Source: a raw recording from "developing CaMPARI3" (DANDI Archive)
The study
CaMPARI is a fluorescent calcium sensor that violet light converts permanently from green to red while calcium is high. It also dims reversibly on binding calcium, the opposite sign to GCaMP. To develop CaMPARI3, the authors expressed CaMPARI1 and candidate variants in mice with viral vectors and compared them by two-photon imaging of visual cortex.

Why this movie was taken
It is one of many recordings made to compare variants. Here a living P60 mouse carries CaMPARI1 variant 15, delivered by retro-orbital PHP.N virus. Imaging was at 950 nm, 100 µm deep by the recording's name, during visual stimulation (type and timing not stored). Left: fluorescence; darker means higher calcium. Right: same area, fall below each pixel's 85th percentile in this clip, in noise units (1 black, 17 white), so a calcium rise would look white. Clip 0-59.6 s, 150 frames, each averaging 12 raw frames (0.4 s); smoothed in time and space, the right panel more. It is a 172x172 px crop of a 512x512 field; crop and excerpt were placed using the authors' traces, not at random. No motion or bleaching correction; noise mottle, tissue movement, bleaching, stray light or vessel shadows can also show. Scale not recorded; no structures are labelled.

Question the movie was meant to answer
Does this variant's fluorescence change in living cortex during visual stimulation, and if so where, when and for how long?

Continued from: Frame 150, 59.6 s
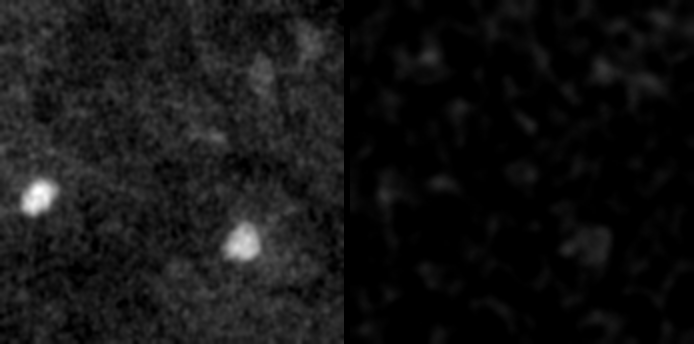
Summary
When a neuron fires, calcium enters through voltage-gated channels and the sensor binds it and dims. Pumps and exchangers then lower calcium, and fluorescence returns. Two bright cells in superficial visual cortex, probably neurons, show dips that fit this cycle. Both start about 15% dimmed and recover by 2.8 s. Both dim together from about 6 s, by 14-16%, and recover by 11.6-12.4 s. A weak shared dip runs from 14 to 18 s. After a shared bright lull near 20.8 s the whole field dims, and the right cell then stays low from 22 to about 29 s. Both dim from about 29.6 s, are lowest at 32.4 s (right about 22%, left about 17%) and recover by about 36 s, the right incompletely. A further joint episode runs from 38 to about 43-45 s. Near 46 s the field dims with little extra in the somata. From 54 to 59 s both dim again, the right more. Neuropil dims by a few per cent at each onset, every 8 s. Repeated recovery shows these dips are reversible, unlike bleaching or photoconversion.

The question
Mostly yes, except that the link to vision is indirect. Fluorescence changes clearly in two somata, in episodes of roughly 4-7 s. The best evidence is 30-36 s: at 33.2-34.0 s both cell bodies stay deeply dimmed while the neuropil has recovered most of its loss, so a field-wide brightness drop fails. The 41.6 s frame repeats this, and the bright somata at 20.8 and 52 s show recovery between episodes. The field hardly shifts sideways, so calcium rises are the likeliest cause, but small focus shifts cannot be excluded. Field-wide dimming adds to every episode, so sizes are approximate. The 8 s rhythm suggests, but does not prove, that the dips are visually evoked, and two selected cells cannot rank variant 15 against others.

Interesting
1. The field follows an 8 s clock. Neuropil falls begin near 6, 14 (weakly), 22, 30, 38, 46 and 54 s, and this rhythm carries about 70% of its variance. Recordings at another depth in this mouse and in one other variant 15 mouse dim every 8 s too, within about 1 s of the same delay after recording start; three others do not clearly. Published work with this sensor used 4 s gratings and 4 or 8 s of grey (PMC9871923); the 4 s version fits. Confidence is fairly high that a repeating protocol event drives this, lower that neuropil calcium does, because blood volume, stray light or focus could follow the same clock. Stimulus logs, blank-screen trials and a calcium-insensitive marker would test it.

2. The two cells share onsets but not sizes. They dim about equally near 6-10 s, the right cell dominates near 24, 32 and 41 s, and both respond weakly near 14 and 46 s. They may prefer different directions. Confidence in the size differences is moderate, in their cause low. Repeated, logged orientations would test this.

3. Somatic recovery usually starts about 4 s after the field-wide onset, so plateaus may last as long as a 4 s stimulus. Recovery then takes seconds, as sensor unbinding alone might: purified CaMPARI1 releases calcium at about 0.29 per second (PMC6202339), and variant 15 may differ. Confidence is low to moderate. Simultaneous spike recording and in vitro kinetics would separate firing from sensor.

